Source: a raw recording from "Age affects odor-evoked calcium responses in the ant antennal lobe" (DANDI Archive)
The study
The authors image the antennal lobe of living clonal raider ants (Ooceraea biroi) by volumetric two-photon microscopy during odour stimulation, and ask whether odour coding differs between young, nurse-like ants (about two weeks old) and older, forager-like ants (about two months old). Five general odorants and two alarm pheromones were used, at 3% or 48% in paraffin oil.

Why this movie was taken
It is one of many trials in that collection, not picked for its content. A 20-day-old worker received 48% isopropanol, a general odorant, triggered from 2.4 to 7.4 s (file metadata say 3 s). GCaMP6s in Orco-positive olfactory sensory neurons reports calcium in their axons in the glomeruli. Right lobe; up is lateral, right is anterior, but the picture may be rotated or mirrored. Top row: mean of 4 planes 25-70 µm deep; bottom: 4 planes 85-130 µm deep. Left: fluorescence; right: dF/F against the first 3 volumes (dark grey none, brighter a rise, black a fall). 40 volumes, 1.21 s apart, 0 to 47.18 s; 0.385 µm pixels. Only 8 of 33 planes are used, so some glomeruli are missed. Depth motion and bleaching are uncorrected and can cause flicker, mottling or dimming.

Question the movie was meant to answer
Does calcium in the glomeruli change around the isopropanol stimulus, and if so where, when and in which direction?

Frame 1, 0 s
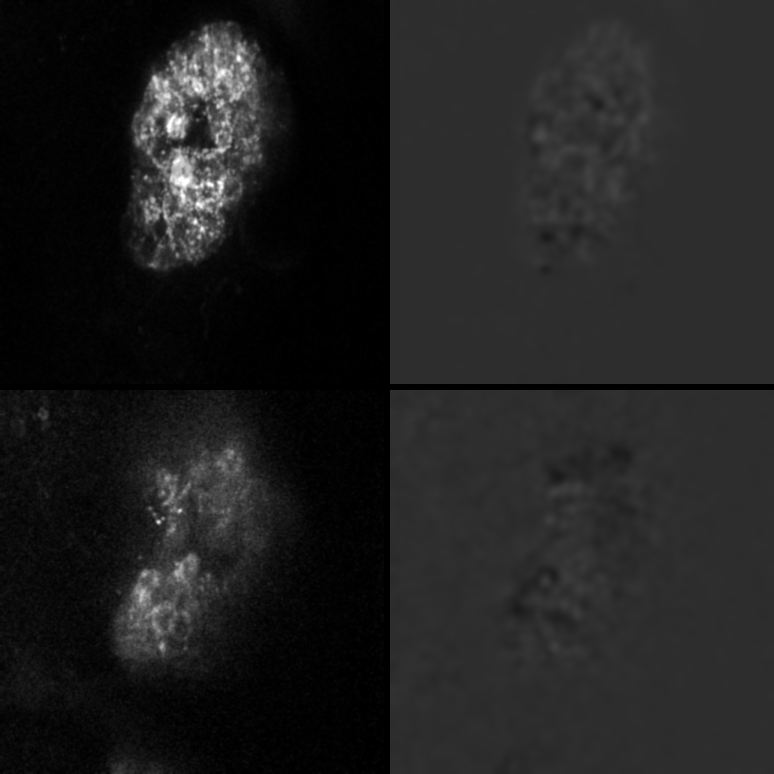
The antennal lobe is the ant's first olfactory relay, and at this moment it is at rest, before the isopropanol arrives. Olfactory sensory neurons in the antenna send axons here. In insects generally, neurons expressing the same odorant receptor converge on one glomerulus, where they contact projection neurons and local interneurons. When an odorant opens receptor-Orco channels, spikes travel down the axon and calcium enters the terminals, so GCaMP6s reports the sensory input to each glomerulus rather than the lobe's output. Local inhibition can also reduce calcium in these terminals.

In the shallow planes, labelled axons fill the lobe with dense, granular neuropil, and two compact, probably glomerular structures stand out beside an unlabelled gap. In the deeper planes the axons form two dimmer clusters. Brighter regions may simply hold more axons or more indicator, so they need not be more active.

The dF/F is nearly flat, as it should be for a volume that helps define the baseline. The faint paired light and dark edges, mainly in the deeper clusters, look more like slight tissue movement than calcium signals. The test now is whether isopropanol, a small alcohol, raises or lowers calcium in a few glomeruli or in many.

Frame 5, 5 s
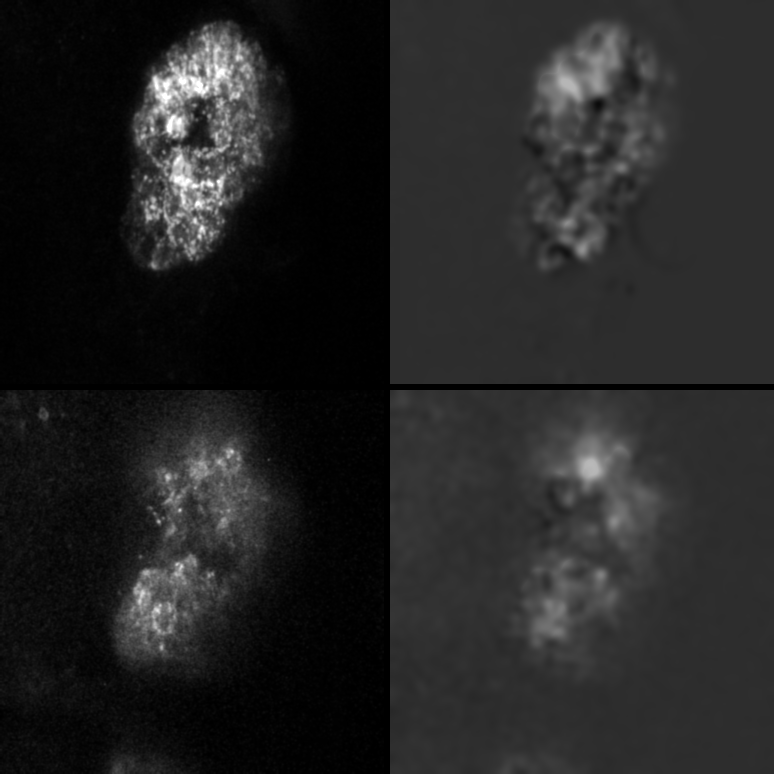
Olfactory sensory neurons have begun to respond to isopropanol, and calcium is rising most strongly in axon terminals at the presumed lateral end of the lobe. In the deeper planes, one compact, glomerulus-sized spot brightens by about a fifth roughly a second after the trigger and by more than half in the next volume, when it also emerges in the raw fluorescence. This is probably one glomerulus whose receptor is well driven by the alcohol, with calcium accumulating as spikes keep arriving. The short lag fits odour travel, spiking and GCaMP6s rise time, which 1.21 s sampling cannot separate.

Shallow axons at the same end follow the same course over a wider patch, so several neighbouring glomeruli probably receive input. The deep medial cluster, the shallow medial end and the anterior shallow border join in only in the latest volume, each gaining roughly 15-25%. That is more than twice their swings before the rise, including the deep cluster's slight dip just before, and a ring of axons in the deep cluster brightens in raw fluorescence, so these are probably weaker or later responders rather than tissue movement alone. The scattered dark spots are not yet evidence of inhibition.

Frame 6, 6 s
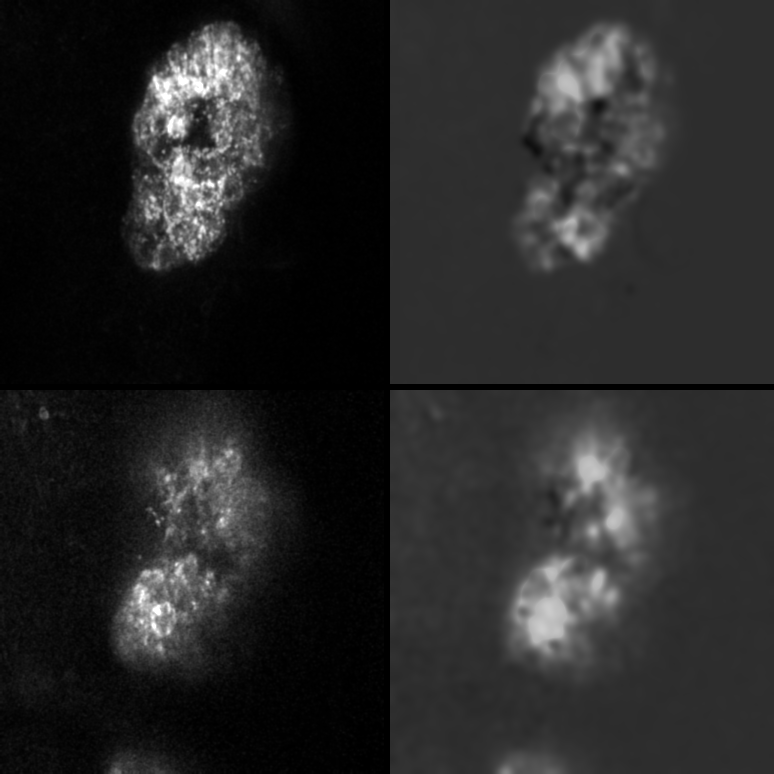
Isopropanol is now driving many olfactory sensory neurons, and their axon terminals carry calcium into glomeruli at both ends of the lobe. The strongest new rise is in the deep cluster at the presumed medial end: a broad patch, faint one volume ago, now matches or exceeds the lateral spot, and the ring of labelled axons there brightens further in raw fluorescence. Tissue movement alone would not produce so large and coherent a gain.

The ring, about 11-13 µm across, probably outlines one glomerulus, since sensory axons favour the glomerular rim in other Hymenoptera. Smaller separate spots along the anterior side suggest further glomeruli with their own receptor inputs. The lateral spot led within the same planes, so the medial lag may reflect less sensitive receptors recruited as odour builds up.

Shallow terminals rise more modestly. An unidentified structure at the medial edge of the field also brightens. The dark patches along the posterior border could still be movement, so inhibition remains unproven.

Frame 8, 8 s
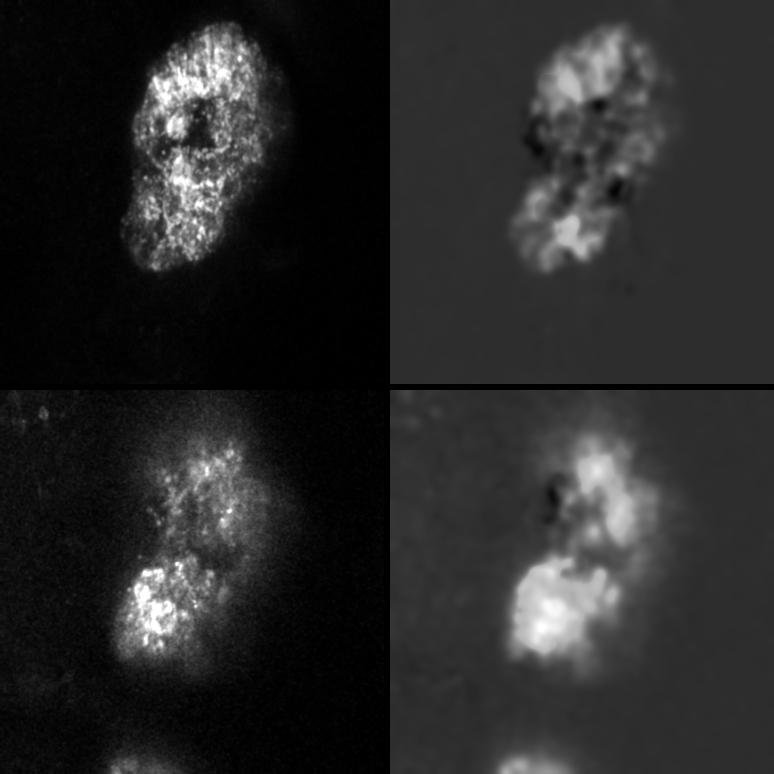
Calcium is still building in the deep sensory axon terminals, even though the 7.4 s trigger-off has passed by about a second; if the pulse lasted only the 3 s given in the file metadata, the odour ended earlier still. The deep medial cluster gains most: between 6 and 7 s the terminals around its first bright patch join in, and by 8 s nearly the whole cluster is raised, with the gain slowing. The ring-shaped, probable single glomerulus is the peak of the response, with nearly three times its resting fluorescence, and it stays recognisable as bright clumps light up beside it. Several neighbouring glomeruli are therefore probably active, although plane averaging and scattered light could merge them.

Deep lateral terminals gain less, with the anterior spots widening into a band, while shallow lateral and anterior terminals have just passed their peak and shallow medial ones are near theirs. This spread of time courses suggests receptor types with different sensitivity or adaptation. Lingering odour, slow calcium clearance and GCaMP6s's slow decay could all sustain the signal.

The dark posterior patch in the deep lateral cluster persists and deepens, so it is not random flicker. Inhibition of tonic input is possible, but steady drift would look alike.

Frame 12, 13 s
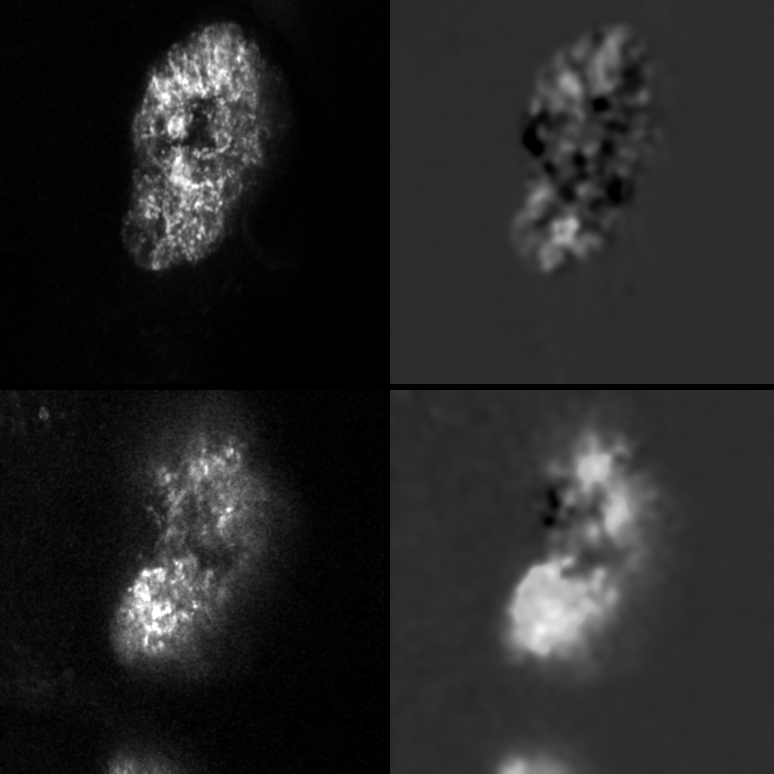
The sensory input is now splitting by depth: shallow axon terminals have lost about half of their peak gain, while deep terminals lose much less. Shallow patches at both ends fade steadily from 8 to 13 s, and the weak anterior rise is nearly gone. The deep medial cluster as a whole edges up to a plateau that lasts until about 11 s, and by 13 s it is only slightly below its 8 s level. The deep lateral spot and its anterior band both slip back by roughly a fifth.

All these axons carry GCaMP6s, so slow indicator decay alone cannot explain the difference. Deep receptor neurons probably keep firing longer, perhaps because their receptors are more sensitive to lingering isopropanol, or their larger calcium load takes longer to clear.

Dark patches in the shallow neuropil deepen and spread in fixed places, especially posteriorly and through the centre. Inhibition after the odour would fit, but fading responses could also unmask drift or bleaching. Recovery towards baseline would favour inhibition; persistence would favour the others.

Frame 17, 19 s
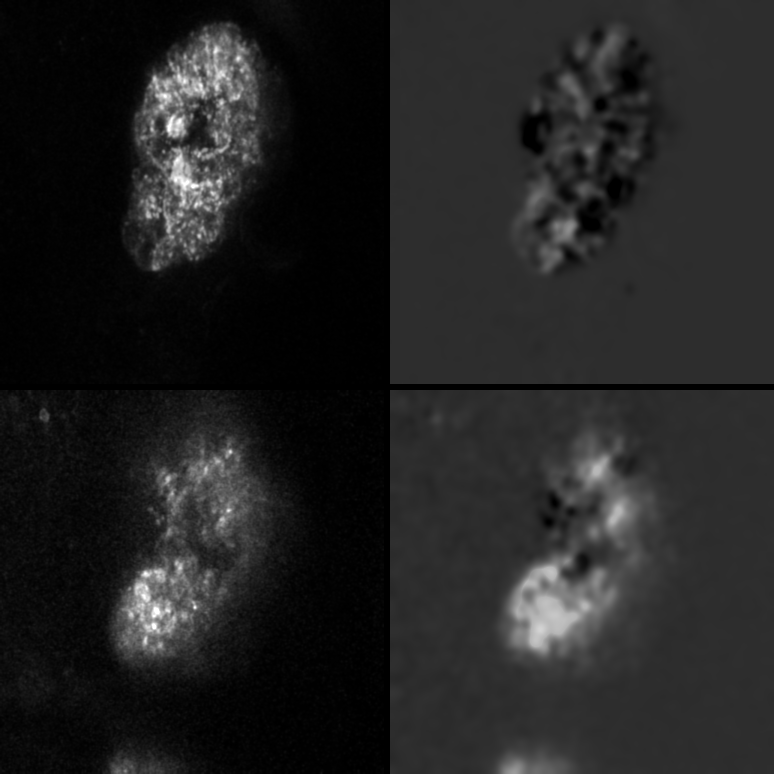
Calcium is now draining from the deep axon terminals too, but slowly. The deep medial cluster, still almost uniformly raised at 13 s, dims and breaks into patches by 19 s, and its raw fluorescence falls as well. A core toward its medial end stays highest, but the core, the rest of the medial cluster, the deep lateral spot and the anterior band have all fallen to about half of their own peaks. The deep terminals therefore seem to recover at similar relative rates, and the core stands out mainly because it started higher. The lateral spot and anterior band also drop abruptly near 15-16 s as the grain pattern changes, so slight tissue shift probably adds to the patchiness.

Nearly 12 s after trigger-off, the deep signal has outlasted what GCaMP6s decay alone would usually explain. Some receptor neurons are probably still firing, perhaps to lingering isopropanol, or their terminals clear calcium slowly. In flies, a 5 s odour pulse also recruits calcium stores in these terminals (PMC3226658).

Shallow terminals keep fading, with only a weak medial remnant. The dark patches do not recover: they deepen along the anterior-medial shallow border, and another grows at the lateral edge of the deep medial cluster. This favours drift or bleaching over brief inhibition, though prolonged inhibition remains possible.

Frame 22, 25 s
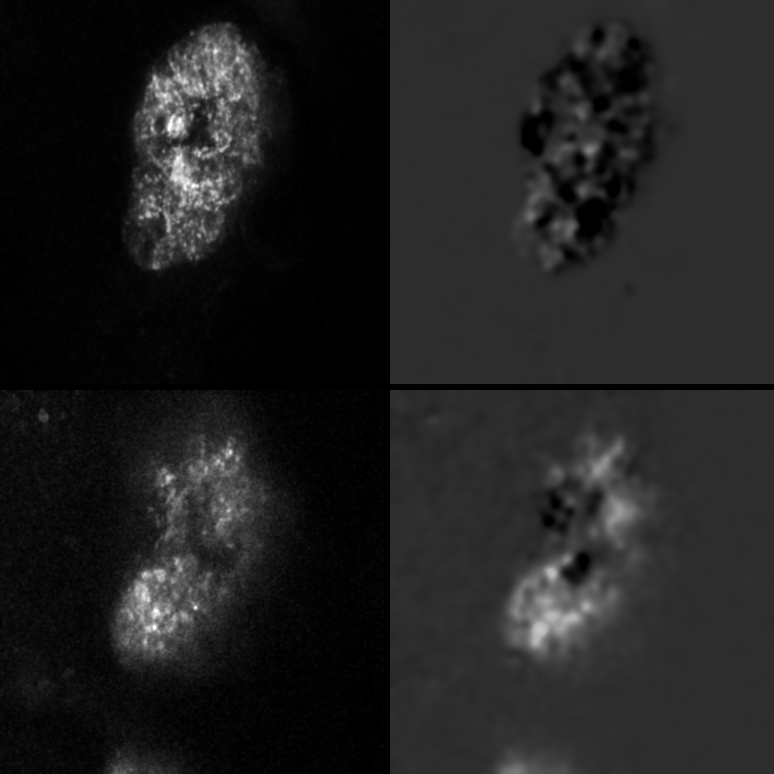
The deep axon terminals are still returning toward rest, and the medial core that held out longest at 19 s is now giving way. Over these six seconds its continuous raised patch breaks into small bright grains, with a brief dip and partial rebound near 23-24 s that is probably tissue movement rather than renewed firing. The grains may be individual terminals or axon bundles clearing calcium at different rates. Sensory drive is therefore probably ending, although calcium remains above baseline nearly 18 s after trigger-off.

The deep lateral spot has thinned to a streak, while the anterior band fades less. The structure at the medial edge of the field dims alongside the deep cluster, so it may be labelled, odour-driven neuropil.

In shallow terminals the medial response is almost gone. Dark patches there and beside the deep medial cluster enlarge in place. Uniform bleaching would lower dF/F more evenly, so drift now seems likelier than bleaching alone; lasting inhibition is not excluded.

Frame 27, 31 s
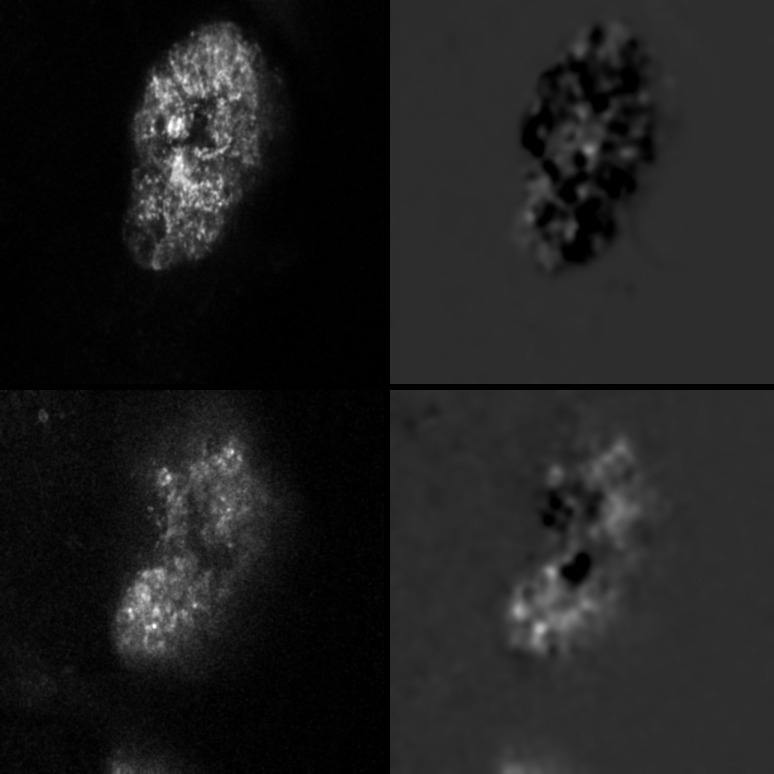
Calcium in the deep axon terminals keeps falling slowly, without any new response, so the odour-driven input is probably still winding down. The deep medial cluster loses its general raised level first on its anterior side. By 31 s its highest signal is confined to a few grains at the posterior and medial margins, which barely change place. That stability suggests fixed terminals or axon bundles with slower calcium clearance or residual firing. The anterior band dims and the original lateral spot halves, yet both stay above baseline almost 24 s after trigger-off. The outer end of the lateral streak does not dim, so it may be tissue moving into view rather than calcium. The structure at the medial edge fades more slowly, again consistent with labelled neuropil.

Shallow terminals fall further below baseline: dark patches join across the anterior side and medial end, with a sharper step near 29 s that partly reverses and is probably movement. The loss is widespread but uneven: the two compact central structures have lost less than a tenth while much of the surrounding neuropil has lost over 15%. Bleaching may therefore contribute, but it is unlikely to act alone, and depth drift could explain the compact dark patch bordering the deep medial cluster; prolonged inhibition remains untested.

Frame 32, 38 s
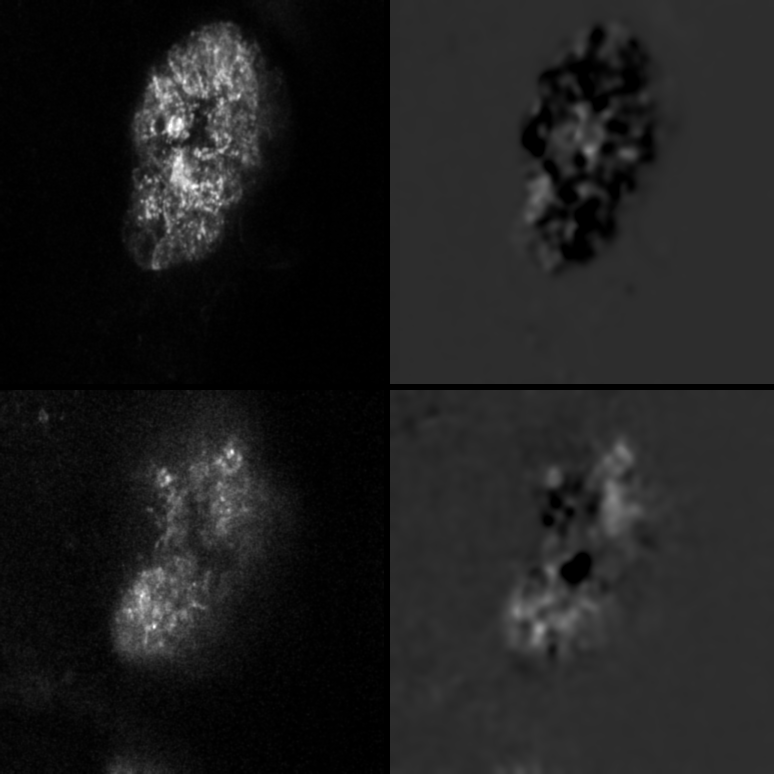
Calcium in the deep medial axon terminals is still drifting down toward baseline, with no sign of new odour-driven input. The posterior and medial grains that stood out at 31 s keep their places but lose contrast, so the last terminals are probably clearing too, about 30 s after trigger-off. The structure at the medial edge of the field fades almost to baseline alongside them.

The deep lateral terminals part company here. The spot that responded first is now close to baseline, whereas the anterior band and the outer end of the lateral streak dip at 35 s, then return to about their 31 s level. The medial cluster dips at the same time, so a brief shift in depth is likelier than renewed firing. The streak's outer end was nearly at baseline around 23 s and has since brightened again, which drift bringing labelled axons into these planes explains better than residual calcium; in the anterior band, residual activity remains possible.

The dark patch beside the deep medial cluster and most of the shallow losses persist without recovering. A small posterior shallow patch brightens amid these losses, which favours some tissue displacement on top of any bleaching; inhibition remains unproven.

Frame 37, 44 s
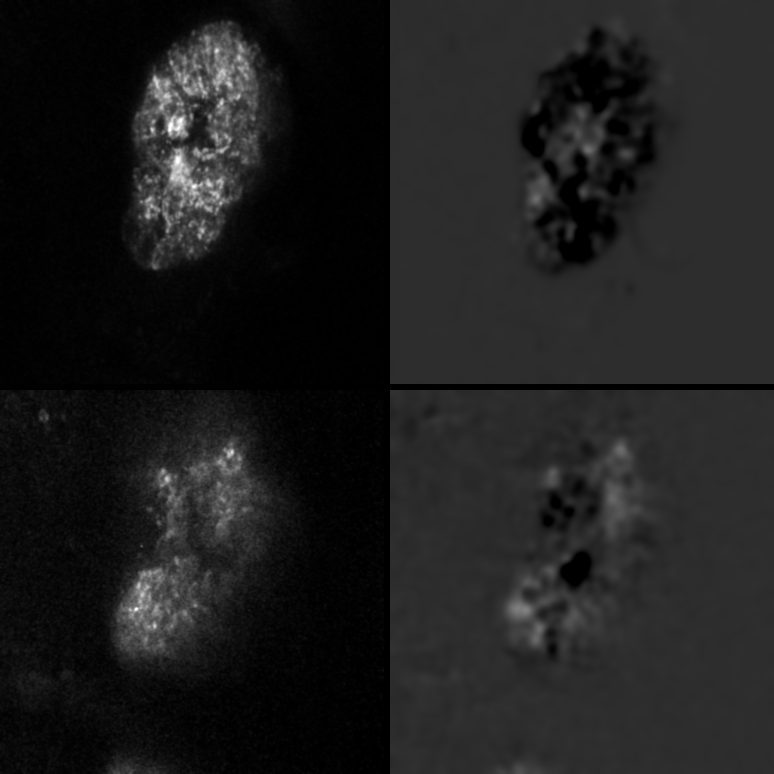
Most of the deep axon terminals have now come close to rest, and no new odour-driven input appears more than 36 s after trigger-off. The centre of the deep medial cluster changes most. Its raised signal thins after 38 s, and from 41 s small spots within it fall below baseline, while grains at the posterior margin stay raised and one brightens slightly at 44 s. Calcium has probably cleared from the central terminals, exposing bleaching or slight displacement that the response had masked. The lone marginal gain is too small and late to count as renewed firing.

The deep anterior band dips at 40 s, rebounds at 41 s, then fades below its 38 s level. A repeat of the 35 s dip again suggests brief movement, and the later fade weakens my earlier suggestion that these terminals had stopped decaying.

Shallow terminals remain mostly below baseline, and the losses deepen slightly in the centre. Without recovery, transient inhibition has little support.

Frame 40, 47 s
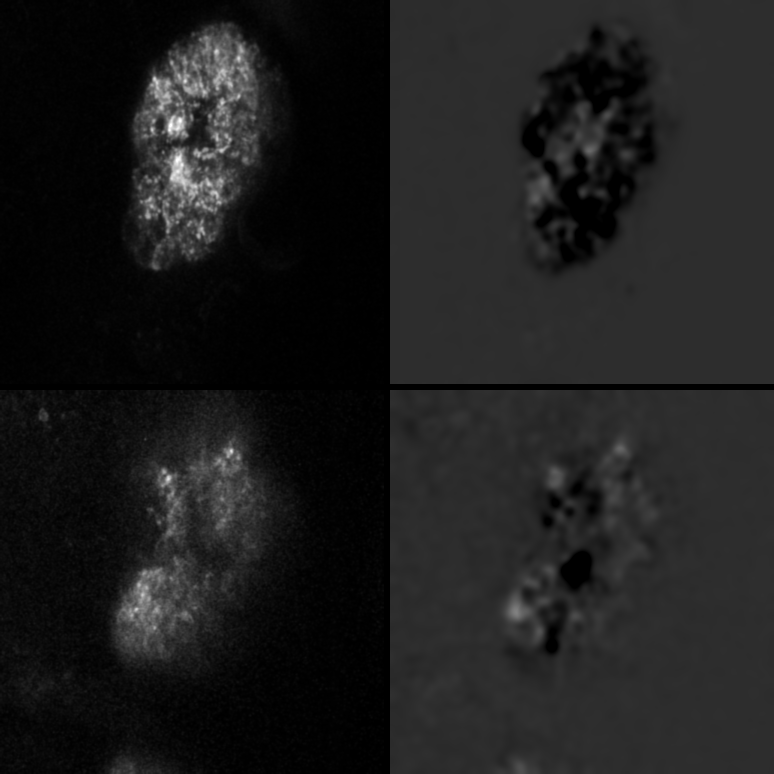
The deep sensory terminals have almost finished returning to rest by the end of the trial, nearly 40 s after trigger-off. The anterior band, still clearly raised at 44 s, fades over the next two volumes to thin remnants and does not rebound, so its earlier persistence was probably slow calcium clearance mixed with movement. The anterior side of the deep medial cluster also falls to slightly below baseline, and its central losses deepen into a continuous strip. Only the posterior grain stays clearly raised there. Because it now sits beside terminals below baseline, slight displacement explains it at least as well as residual firing.

Shallow terminals remain below baseline, and the dark patch beside the medial cluster holds its place. Calcium thus rose within seconds of isopropanol in several probable glomeruli, most strongly in the deep medial cluster. The clearest difference in duration was between depths: shallow gains halved by about 13-15 s, deep ones, medial and lateral alike, by about 19-21 s. The later losses never recover, so bleaching and drift remain likelier than inhibition, which this single trial cannot exclude.

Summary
Orco-positive sensory neurons carry odour information from the antenna to antennal-lobe glomeruli, and GCaMP6s reports calcium in their axon terminals. At 0 s dF/F was nearly flat. Calcium first rose faintly at 4 s, about 1.2 s after the trigger, in a deep lateral spot and in shallow terminals nearby; by 5 s the shallow medial end and the deep medial cluster were joining. At 8 s the deep medial cluster was the strongest responder, led by one ring-shaped, probable glomerulus with nearly three times its resting fluorescence, and several neighbours were probably active. Shallow terminals peaked at 7-8 s, halved by 13-15 s and had mostly lost their gain by 19 s. Deep terminals held a plateau to about 11 s and halved near 19-21 s, medial and lateral alike, then were mostly near or below baseline by 47 s. Receptor types probably differ in sensitivity and adaptation, but lingering odour or slow calcium clearance could also prolong the signal. Many shallow terminals ended below baseline, with a median loss of almost a fifth. The ring seen in the deep medial cluster at 0 s is absent at 47 s, so the sampled tissue probably shifted in depth.

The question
The movie answers this partly. Calcium clearly rises after the isopropanol trigger, starting at 4-5 s, strongest in the deep medial cluster, with others in the deep lateral and anterior neuropil and at both shallow ends. A second isopropanol trial of the same ant repeats the places and the lateral-first order, more weakly, and two other ants also show rises in both depth ranges, larger in the deep planes. In this ant's alarm-pheromone trial the shallow terminals do not rise and only a small deep response appears, later, so delivery alone is unlikely to produce the isopropanol pattern; a solvent trial is still needed. Decreases are unresolved. Dark patches deepen and persist to 47 s without recovery, and similar losses appear in the alarm-pheromone trial, so drift and bleaching are likelier than isopropanol-driven inhibition. Plane averaging prevents a count of glomeruli, and the offset is uncertain because the metadata give a 3 s pulse.

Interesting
1. Deep terminals outlast shallow ones. Their receptors may be more sensitive to residual odour, or calcium may clear more slowly; in flies, 5 s odours recruit calcium stores in these terminals (PMC3226658). I am fairly sure of the difference, unsure of its cause. Varying concentration and pulse length while measuring odour with a photoionisation detector would help; electrical stimulation of the antennal nerve would test clearance without odour.

2. A structure at the medial edge of the field brightens from 5-6 s, peaks at 8 s and fades by 38 s. It also rises in the three other isopropanol trials but barely, or not at all, in the alarm-pheromone and 3% propionic acid trials. It could be part of the opposite lobe or another labelled axon target. The response is clear, the identity a guess. A wider field, axon tracing and stimulation of one antenna would identify it.

3. A bright structure at the lateral edge of the deep medial cluster at 0 s first gains calcium signal, then is lost, leaving a compact dark patch at 38 and 47 s. A patch at the matching place darkens in both other trials of this ant, including the alarm-pheromone one, so displacement is likelier than prolonged inhibition by isopropanol; confidence is fairly high. Motion-corrected analysis of all 33 planes, solvent trials and GABA-receptor blockers would separate them.

